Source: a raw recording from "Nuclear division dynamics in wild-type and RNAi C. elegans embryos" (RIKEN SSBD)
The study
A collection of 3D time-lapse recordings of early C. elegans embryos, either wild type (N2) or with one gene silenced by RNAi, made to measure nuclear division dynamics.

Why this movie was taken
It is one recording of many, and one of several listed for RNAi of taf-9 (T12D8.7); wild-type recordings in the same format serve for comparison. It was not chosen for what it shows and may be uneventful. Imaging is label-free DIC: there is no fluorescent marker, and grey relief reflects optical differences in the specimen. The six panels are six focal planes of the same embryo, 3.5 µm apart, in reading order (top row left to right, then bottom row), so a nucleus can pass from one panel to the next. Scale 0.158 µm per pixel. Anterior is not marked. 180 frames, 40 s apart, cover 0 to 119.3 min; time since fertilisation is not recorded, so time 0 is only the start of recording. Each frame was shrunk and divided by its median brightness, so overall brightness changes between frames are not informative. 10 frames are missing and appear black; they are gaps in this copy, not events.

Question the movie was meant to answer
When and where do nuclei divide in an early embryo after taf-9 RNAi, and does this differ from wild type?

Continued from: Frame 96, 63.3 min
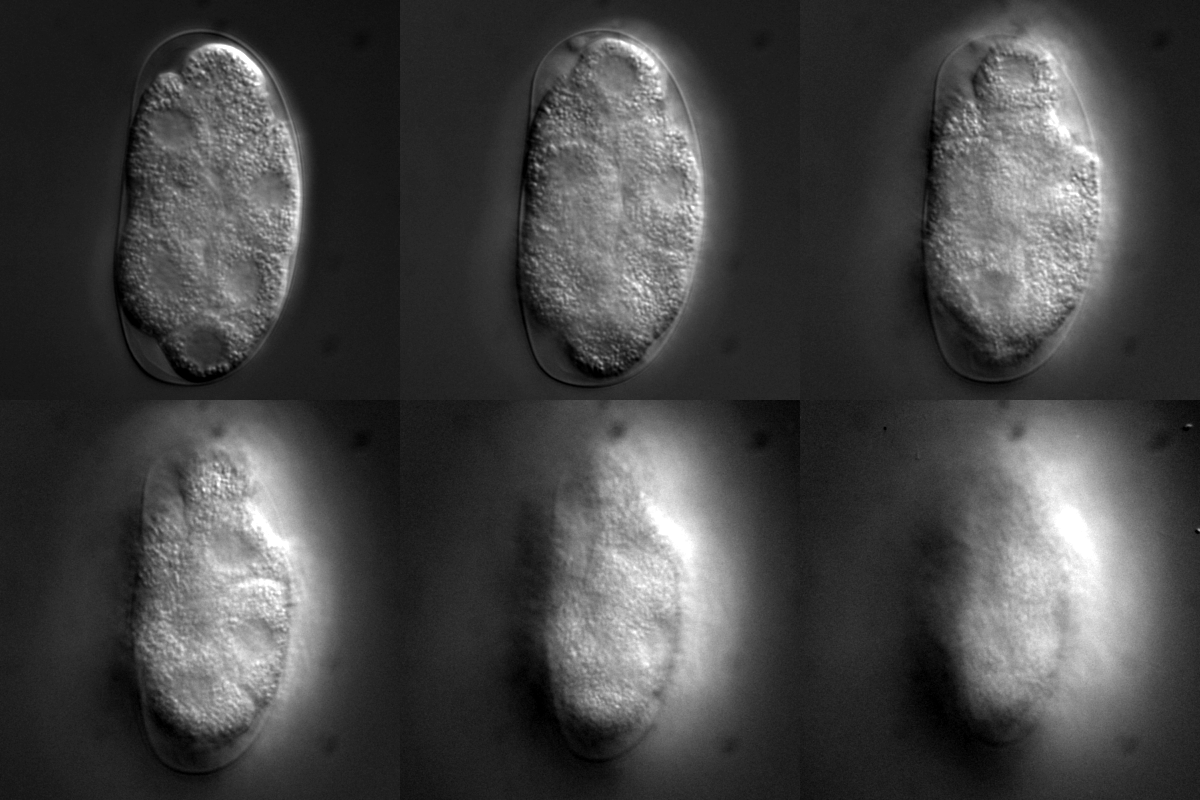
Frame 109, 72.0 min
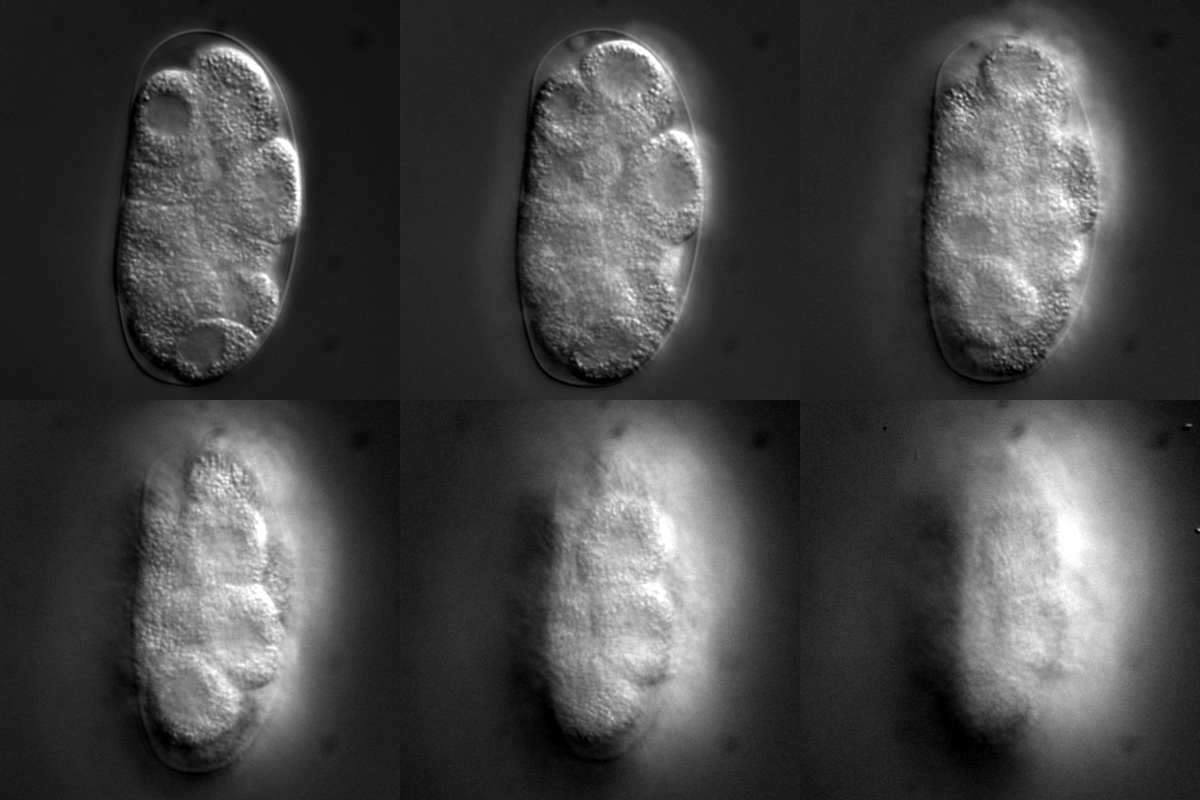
Division sweeps through the endomesoderm and then C, while the AB cells remain in interphase. A deep cleft cuts the mid-ventral flank by 64.6 min, soon after MS lost its nuclear outline, so MS is probably in cytokinesis toward MSa and MSp, about 18 min after EMS divided. At 64.6 the posterior ventral cell, probably E, is stretched along the ventral flank without a furrow. By 66.0 a second notch farther back splits it into an anterior and a posterior lobe, Ea and Ep, only a minute or two after MS, the normal order. Ep's nucleus re-forms beside the polar P3 nucleus by 66.7, and by 68 min the flank is smoothing as furrow tension falls and adhesion spreads.

C follows. Its large yolk-free nucleus, dorsal to P3, lasts to about 68 min and is gone by 69.3, when a new interface and a posterior-dorsal lobe appear, about 20 min after P2 divided. P3 stays in interphase, consistent with the slower germline lineage.

Dorsally, AB cells round up and bulge from about 68 min, with large, crisp nuclei by 72.0, which fits late interphase.

E's own cycle of about 19 min is not a sign of early gut division; in wild type the long cycle of 40-42 min belongs to Ea and Ep (PMC4152275), which have just been born.

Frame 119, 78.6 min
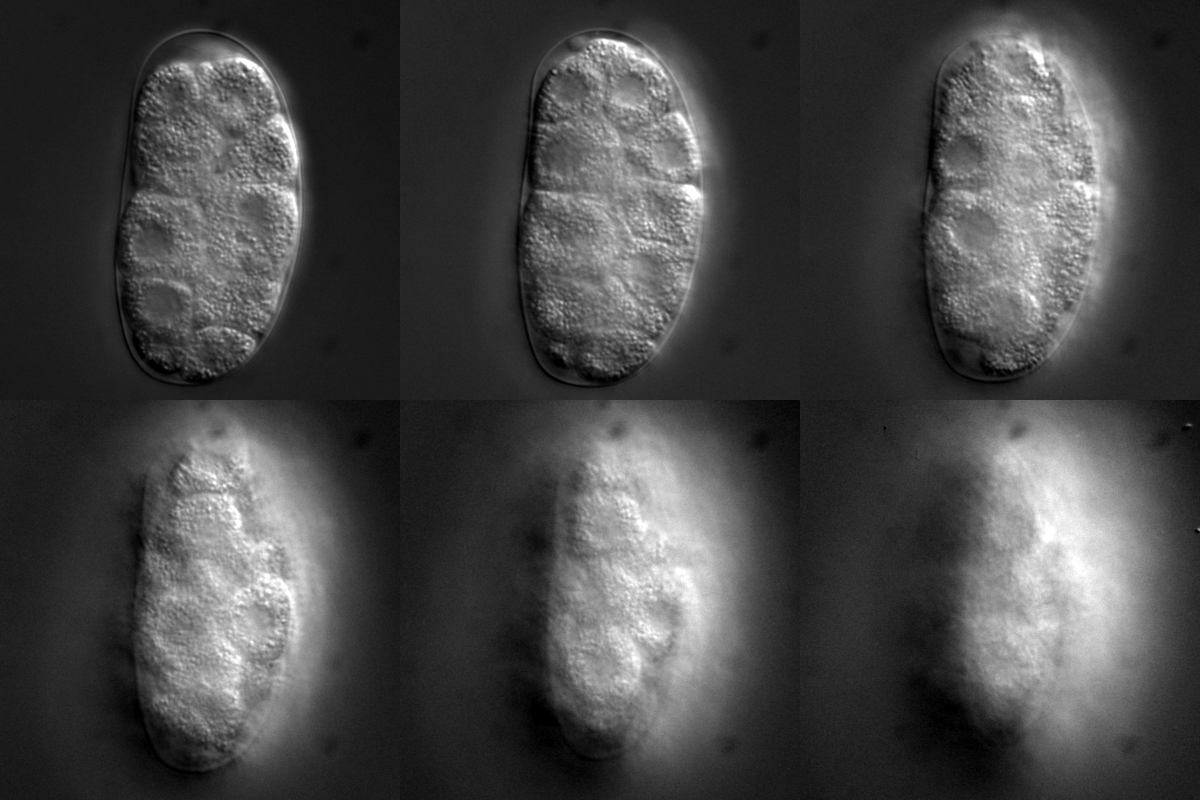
The AB lineage completes another largely synchronous division round, and the germline precursor divides with it, carrying the embryo toward the 24-cell stage. The rounded AB cells keep large nuclei until about 74 min. Those nuclei are lost by 75.3 as their boundaries rearrange, and a notch appears between two anterior lobes by 76.6. By 78.6 paired smaller cells with small, re-forming nuclei fill the anterior half, and their contacts have flattened. This comes about 18 min after the previous AB furrows, so taf-9 RNAi still causes no obvious delay. A large posterior cell in the third and fourth planes loses its nucleus in step at 74.6, so it is probably also an AB descendant.

At the posterior pole, the nucleus of the cell that is probably P3 fades by 74.6. The cell widens, a furrow cuts in from the pole at 76.0, and two small cells lie side by side by 76.6. They are probably P4, the germline founder, and D, which would complete the set of founder cells about 26 min after P2 divided.

Two ventral cells, at mid-length and toward the posterior, show crisp interphase nuclei in the first plane from 75-77 min. They lie where Ea and Ep formed at 66 min, and both stay in interphase through the AB round. Neither is clearly ingressing.

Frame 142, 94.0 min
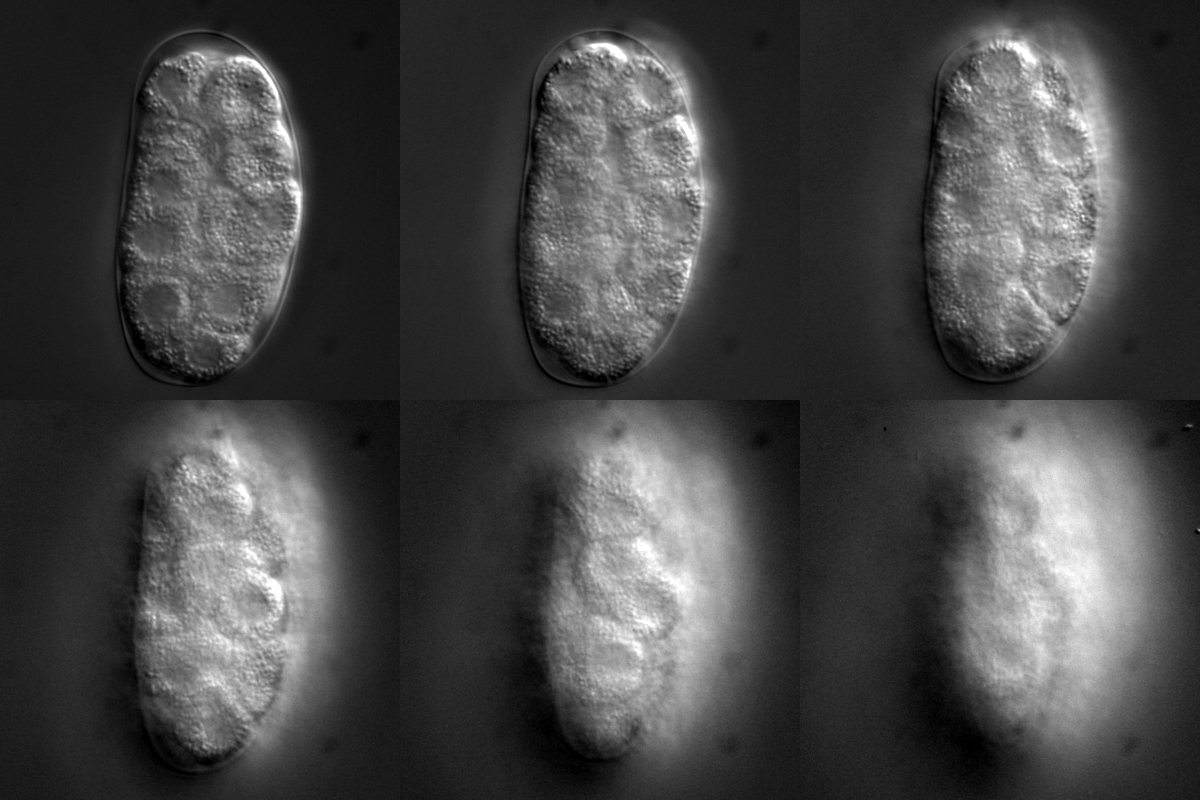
The MS daughters divide while the gut precursors stay in interphase, separating two lineages born within minutes of each other. Small AB nuclei present at 78.6 min enlarge and become well defined in anterior and dorsal cells by 86-94 min, with no new AB furrow 15-16 min after the last round, compatible with their normally lengthening cycle.

Two mid-length nuclei in the second and third planes, at the places of MSa and MSp, persist to about 85-86 min and are lost by 86.7. New interfaces and a notch follow at 87-88, about 22 min after MS divided, as in wild type (22-24 min, PMC4152275). A deep dorsal nucleus also loses definition; it may belong to a C descendant, but depth shifts prevent secure matching. Cell number is probably near 26-28.

The posterior ventral cell, probably Ep, keeps a crisp nucleus and unchanged outline throughout, already about 28 min after E divided. The mid-ventral nucleus, probably Ea, is indistinct at 80.6-85.3 min and then returns crisp, undiminished and within similar borders. With no furrow or smaller daughters seen, a shift in depth is likelier than a division.

Gut-precursor division in step with MS daughters, a feature expected if the gut programme failed, is therefore not seen in Ep. No cell clearly ingresses.

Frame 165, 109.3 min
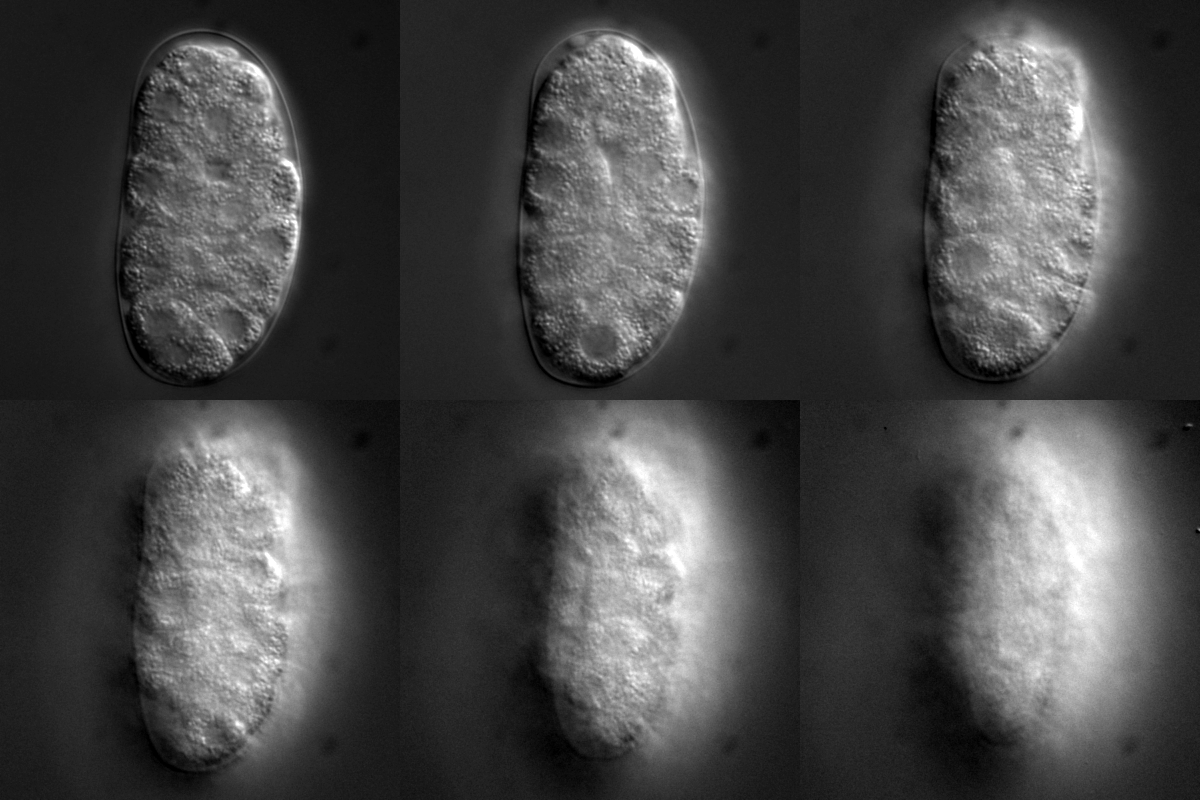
The AB descendants have probably gone through another broadly synchronous division round, and the gut precursors appear to enter mitosis just behind them, carrying the embryo toward the mid-forties in cell number. AB nuclei remain large in the anterior and along the dorsal flank through 99-101 min, then most lose definition by 104.0. Smaller cells with new interfaces fill these regions by 106.6-109.3, though individual sister pairs cannot be followed. This comes roughly 27 min after the previous AB round, against about 18 before, the lengthening normal for this stage.

The two ventral cells identified as Ea and Ep keep large, crisp nuclei through the AB breakdown. Ep's is lost between 105.3 and 106.6 min, and Ea's breaks up into an ill-defined smooth patch around 106.6-107.3. Mitosis would fit, about 40 min after E divided and 20 min after the MS daughters, close to the wild-type 42 ± 2 and 19 min (PMC4152275), but no furrow is resolved and movement in depth could contribute. Ea's nucleus shifts about 3 µm away from the ventral surface between 94 and 104 min; this could be ingression, although neighbours sealing over it cannot be seen.

One cell at the posterior pole stays out of this round: its nucleus appears in the second plane by 99.3, then stays crisp and round through 109.3. It could be P4 or D; a shift in depth may have exposed it.

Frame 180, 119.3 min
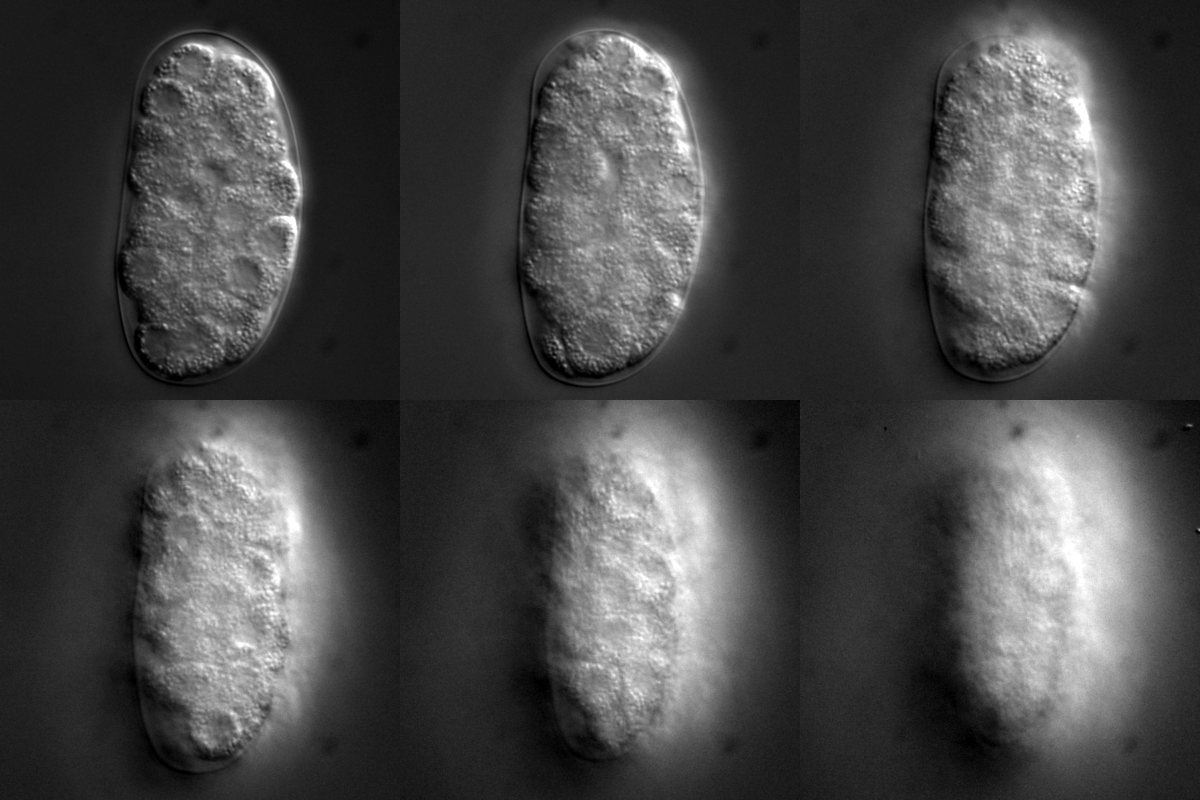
The AB descendants are spending this interval in interphase after their last division round. Nuclei sharpen in small anterior cells and along both flanks by 114-119 min, and no synchronous boundary rearrangement recurs some 15 min after envelopes were lost near 104. This fits the progressively longer AB cycle expected at this stage.

From about 114 min, a cell on one flank of the posterior half rounds outward beneath a deepening notch, and its crisp nucleus is clear at 119.3. That favours changing contacts or cortical tension over a furrow.

At the posterior pole, the crisp nucleus in the second plane persists to about 116 min, then gives way to a broad, ill-defined smooth area by 119.3. Its cell may be entering mitosis, but movement between planes is equally possible, as neighbouring posterior nuclei also shift and a new step appears at the pole.

The recording ends without resolving the gut precursors' daughters among their neighbours, so their internalisation remains open. Zygotic transcription is required for gastrulation (PMC4991786), which makes that the main test of taf-9 loss still unanswered; division timing has shown no clear defect.

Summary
Early embryos run on maternal products: cortical polarity makes divisions unequal, and lineages then cycle at different rates. Cortical contractility formed a deep pseudocleavage constriction by 2.0 min that relaxed by 4.7, as the pronuclei met near the posterior. Probably pulled by astral microtubules, they centred by 6.7 and lost their outlines by 8.7. The zygote furrowed at about 12 min into a larger AB and smaller P1. AB entered mitosis first (22.7-24.0) and furrowed at 26, with P1 about two minutes later, giving four cells by about 30 min. ABa and ABp entered mitosis at 38-40 min, EMS furrowed by 46.7, and P2 divided by about 50. Further AB rounds came near 57, 75-78 and 104 min. Between them MS cleaved at about 64.6, E at 66, C near 69 and P3 at 76, and the MS daughters entered mitosis near 86. The gut precursors, Ea and Ep, apparently waited until 105-107. The embryo ended as a compact mass of probably forty-odd cells, mostly in interphase.

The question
Largely yes for when, partly for where. Nuclei divide asynchronously in the normal order: zygote (8.7-14.0 min), AB before P1 (22.7-29.3), ABa/ABp (38.0-42.0), EMS (43.3-46.7), P2 (48.7-50.0), then MS, E, C and P3 (62-76). The later AB rounds are visible as group events, but individual sisters are not traceable. Successive AB rounds are about 16, 15, 18 and 27 min apart here, against about 16, 15, 18 and 28 min in one wild-type recording of the same format (N2_070111_02), so the AB clock is not measurably altered. Ep, followed by position, stays in interphase from 66 to about 105 min, roughly 40 min, while the MS daughters take about 22; published wild-type values are 42 and 22-24 min (PMC4152275). Ea agrees, apart from a few minutes when its nucleus is indistinct. The gut-specific cycle lengthening therefore appears intact. Gastrulation, which needs zygotic transcription (PMC4991786), remains unresolved, lineages are unlabelled and knockdown was not verified, so weak RNAi or a later effect cannot be excluded.

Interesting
1. The gut precursors delayed division by about 20 min relative to the MS daughters, although their mothers divided within two minutes of each other. This lengthening depends on high WEE-1.1 expression induced in E (PMC4152275), so enough zygotic expression may survive taf-9 RNAi, or knockdown may be weak. Confidence is good for Ep, moderate for Ea. A wee-1.1 reporter or RNA measurement, with taf-9 knockdown measured and ama-1 RNAi as a positive control, would separate these.

2. The pseudocleavage constriction resembled completed cytokinesis at 2.0 min, then relaxed by 4.7. This could reflect strong anterior contractility or ordinary variation; the reversal is certain, its unusual depth is not. Measuring furrow depth in wild-type recordings, and myosin-GFP with and without taf-9 RNAi, would test it.

3. The cluster probably rolled inside the shell near 52-55 min, with cells shifting oppositely in depth, after the deep ABa daughter had pulled back from the anterior shell (43-45 min). Cortical flow, division forces or passive settling could contribute. Confidence is moderate for rolling, low for mechanism. Membrane and myosin markers, compared across free and compressed embryos, would test it.

